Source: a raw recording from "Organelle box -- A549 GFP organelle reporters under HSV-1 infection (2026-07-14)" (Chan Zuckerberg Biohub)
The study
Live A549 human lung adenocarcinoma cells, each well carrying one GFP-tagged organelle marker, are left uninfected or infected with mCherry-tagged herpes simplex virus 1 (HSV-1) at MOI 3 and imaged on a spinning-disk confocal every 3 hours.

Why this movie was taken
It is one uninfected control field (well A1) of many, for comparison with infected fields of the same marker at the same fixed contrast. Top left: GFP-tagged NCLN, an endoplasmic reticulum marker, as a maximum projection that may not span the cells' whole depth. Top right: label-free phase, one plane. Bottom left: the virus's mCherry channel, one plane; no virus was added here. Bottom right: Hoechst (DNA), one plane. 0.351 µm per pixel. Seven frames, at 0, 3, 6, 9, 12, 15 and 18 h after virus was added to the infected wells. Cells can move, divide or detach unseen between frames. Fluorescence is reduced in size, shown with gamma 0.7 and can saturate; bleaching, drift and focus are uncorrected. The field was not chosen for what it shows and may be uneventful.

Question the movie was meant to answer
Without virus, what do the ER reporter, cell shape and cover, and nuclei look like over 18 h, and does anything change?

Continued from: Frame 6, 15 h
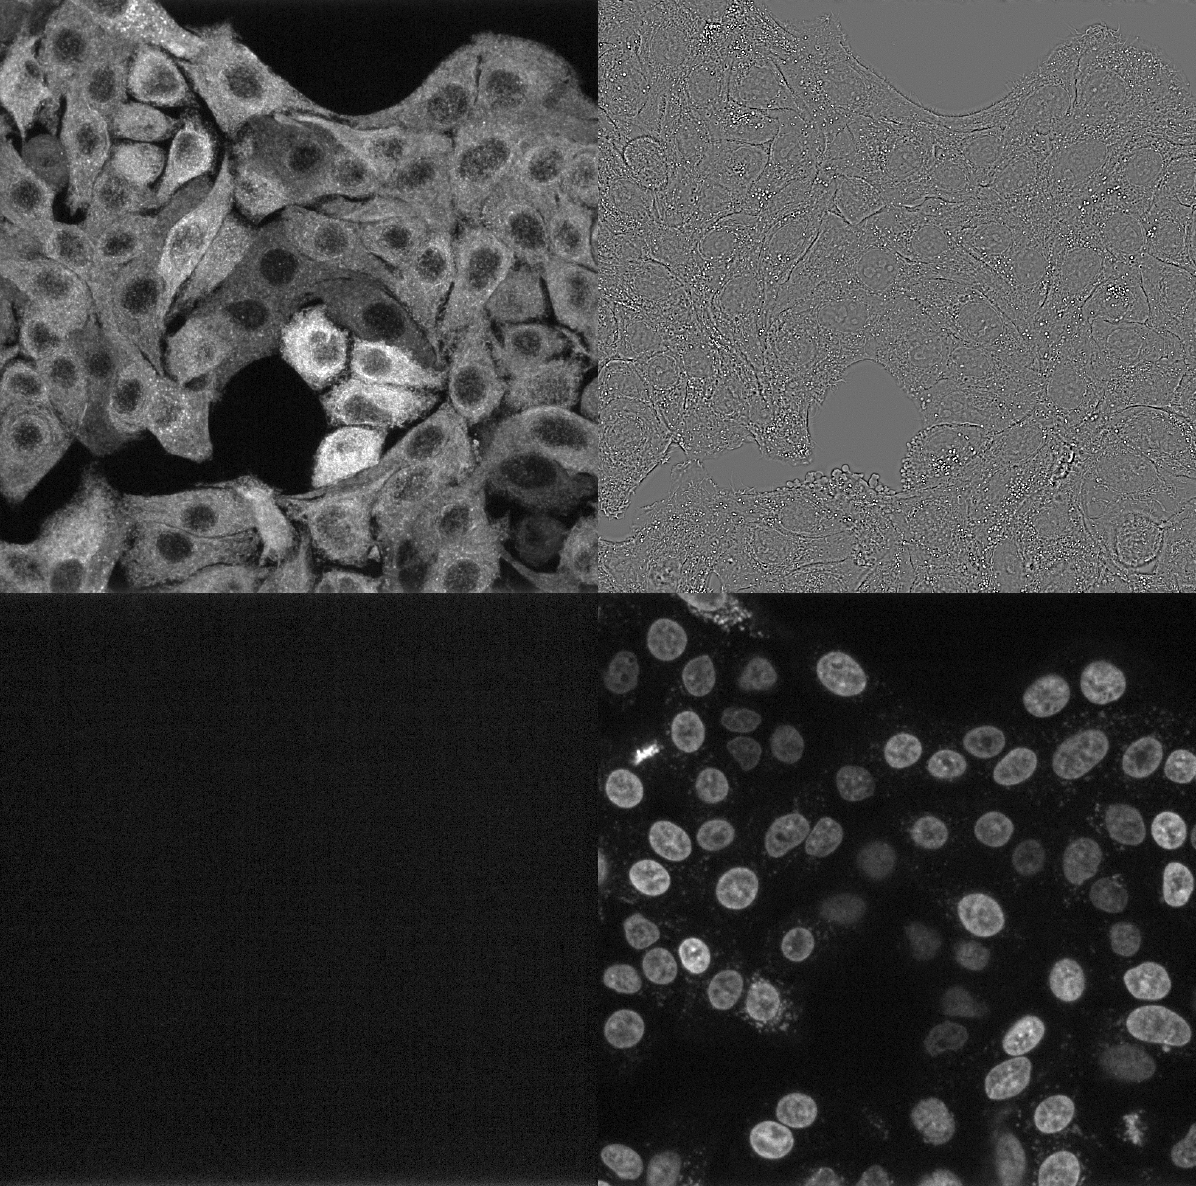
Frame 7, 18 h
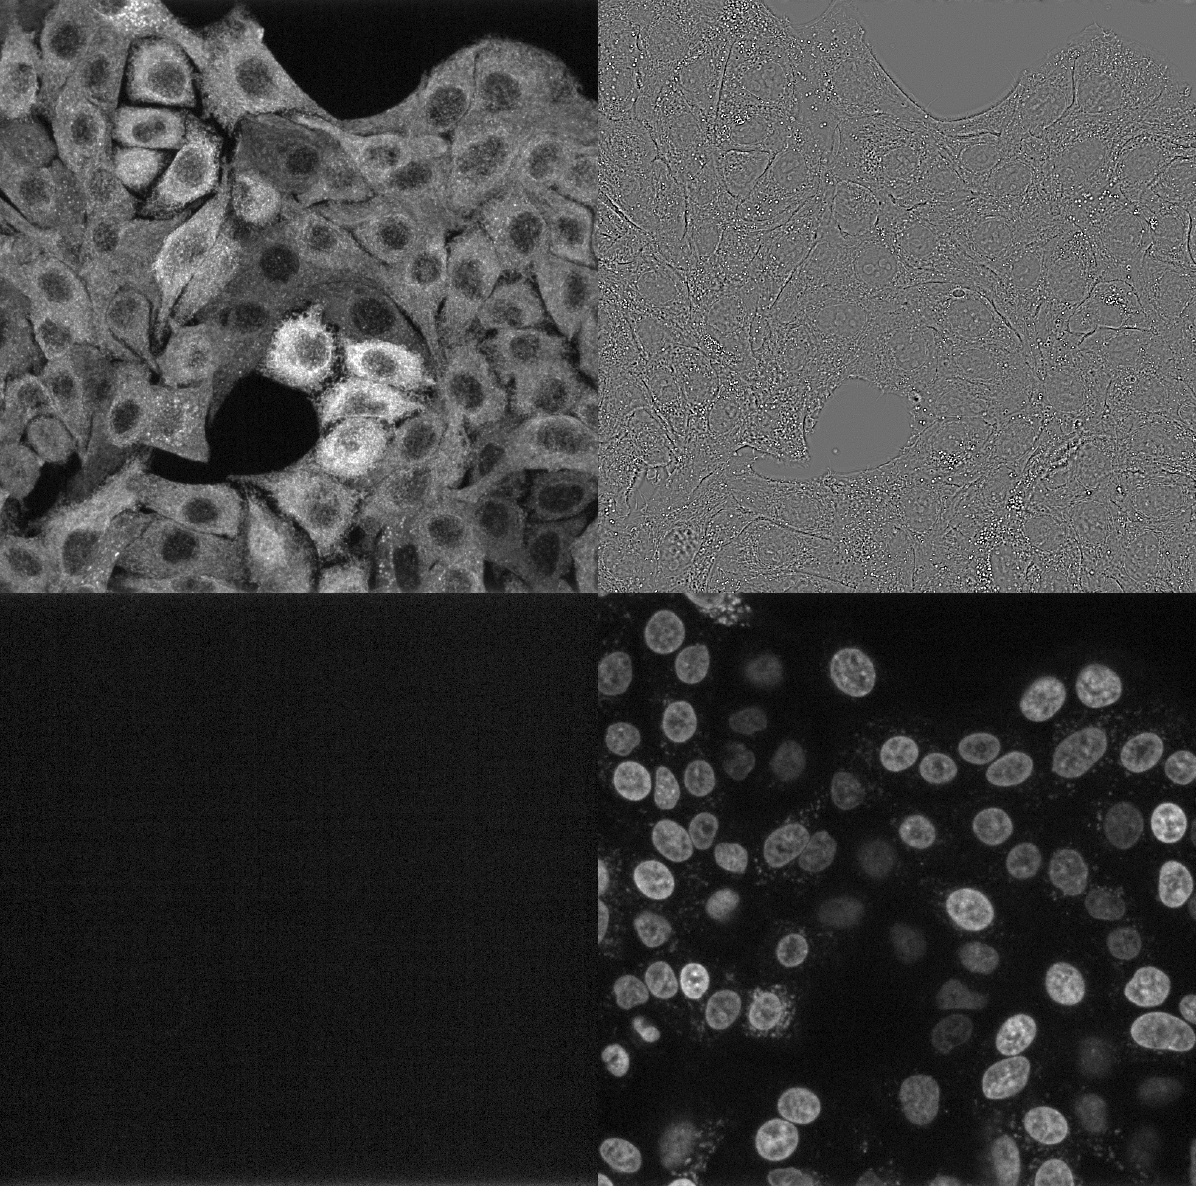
The uninfected cells continue to divide and fill open substrate. At the far-left edge, the large cell beside the gap's outer arm has given rise to two rounded cells with small, compact, bright chromatin masses, probably in late telophase. Farther into the sheet, midway between this edge and the NCLN-bright spindle-shaped cell, another cell has apparently divided unseen: its nucleus of about 180 µm² is replaced by two of about 80–95 µm², one in a newly compact cell. The metaphase plate seen nearer the upper margin at 15 h is gone, and two small interphase nuclei near its old position are probably its daughters. The clumped chromosomes on the far side have also given way to dim interphase nuclei, suggesting division, although crowding makes the daughters hard to assign.

Cells below the gap now meet those above it, cutting the outer arm off as a small residual opening. The rounded centre narrows from about 38 to 32 µm, more than in either of the two preceding intervals, as cells advance from above and below. Its blebbed margin is smooth again, and the narrow NCLN-positive body has been replaced by a broader, tapered cell, so lasting injury there looks less likely.

The probable clone of four remains strongly NCLN-positive. ER elsewhere stays reticular-to-diffuse and weaker over nuclei, with mCherry blank: without virus, rounding and local NCLN changes mainly accompany division and spreading.

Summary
These A549 cells form an epithelial sheet that spreads by crawling and grows by division. The ER, a continuous membrane network marked by NCLN, extends to each cell's edges and is shared out when cells divide. At 0 h the sheet had open gaps and no clear mitosis. By 3 h cells were extending into small openings. At 6 h a strongly NCLN-positive cell at the gap had rounded with condensed chromosomes, and by 9 h it was two respread daughters with re-formed nuclei. Further divisions followed: a telophase or early G1 pair at 9 h, probable telophase and prometaphase cells at 12 h, two more mitotic cells at 15 h, and a late-telophase pair at 18 h. About eleven divisions can be traced in all, several only from before and after. By approximate count, nuclei in view rose from about 60 to nearly 80, through division and probably some entry from outside. Meanwhile cell cover rose from about 67% to 86% of the field, and cells crossed most of the main gap, leaving a rounded opening and narrow remnants.

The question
Without virus, the cells stay attached and spread, and their interphase nuclei remain mostly smooth, textured ovals. NCLN stays reticular-to-diffuse and weaker over nuclei, with persistent differences between cells, but its typical level over cells falls by about a quarter. Two other uninfected fields fade about as much, so this is a shared baseline; bleaching, thinning and reduced reporter level cannot be separated. What else changes is cell number, cover and, briefly, the shape, chromatin and ER of dividing cells, clearest at 6, 9, 12 and 15 h; 0 and 18 h show the gain in cover. mCherry shows no cell-filling signal. The movie answers clearly for cover and nuclei, but only partly for the ER: projection, thickness and focus limit fine structure and intensity, Hoechst dimming cannot be interpreted, and this is one field. Rounding, loss of a normal nucleus, or a fall in NCLN of this size is therefore not specific to infection.

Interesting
1. The two brightest gap cells apparently became four equally bright cells by 12 h, dividing within hours of each other. They may be sisters that inherited high NCLN-GFP expression and similar cycle timing. Inheritance is likely; sisterhood is a guess. Imaging every few minutes with lineage tracking, and regrowing sorted bright cells, would test it.

2. Cells nearly filled the gap's outer arm between 9 and 18 h, but its rounded centre only narrowed from about 39 to 38 µm by 15 h, then to 32 µm by 18 h. In MDCK sheets, concave edges favour actomyosin contraction and sheet-like ER, convex edges crawling and ER tubules (PMC12527913). That could explain the difference, as could local cell density; the late narrowing shows the centre was not fixed. The difference is measured, the mechanism speculative. F-actin, myosin and sharper ER imaging, edge laser cuts and myosin inhibition would test it.

3. One gap-border cell keeps Hoechst specks beside its nucleus, in a region with NCLN puncta, from 0 to 18 h; a cell at the upper edge has brighter specks, with clearer NCLN overlap at 9 and 15 h. Tagged protein may be reaching lysosomes, perhaps by ER-phagy. Persistence is fairly certain, but overlap is weak in the gap cell and Hoechst is one plane against projected NCLN. LAMP1 co-imaging and autophagy inhibition would test this, with mycoplasma PCR to exclude contamination.

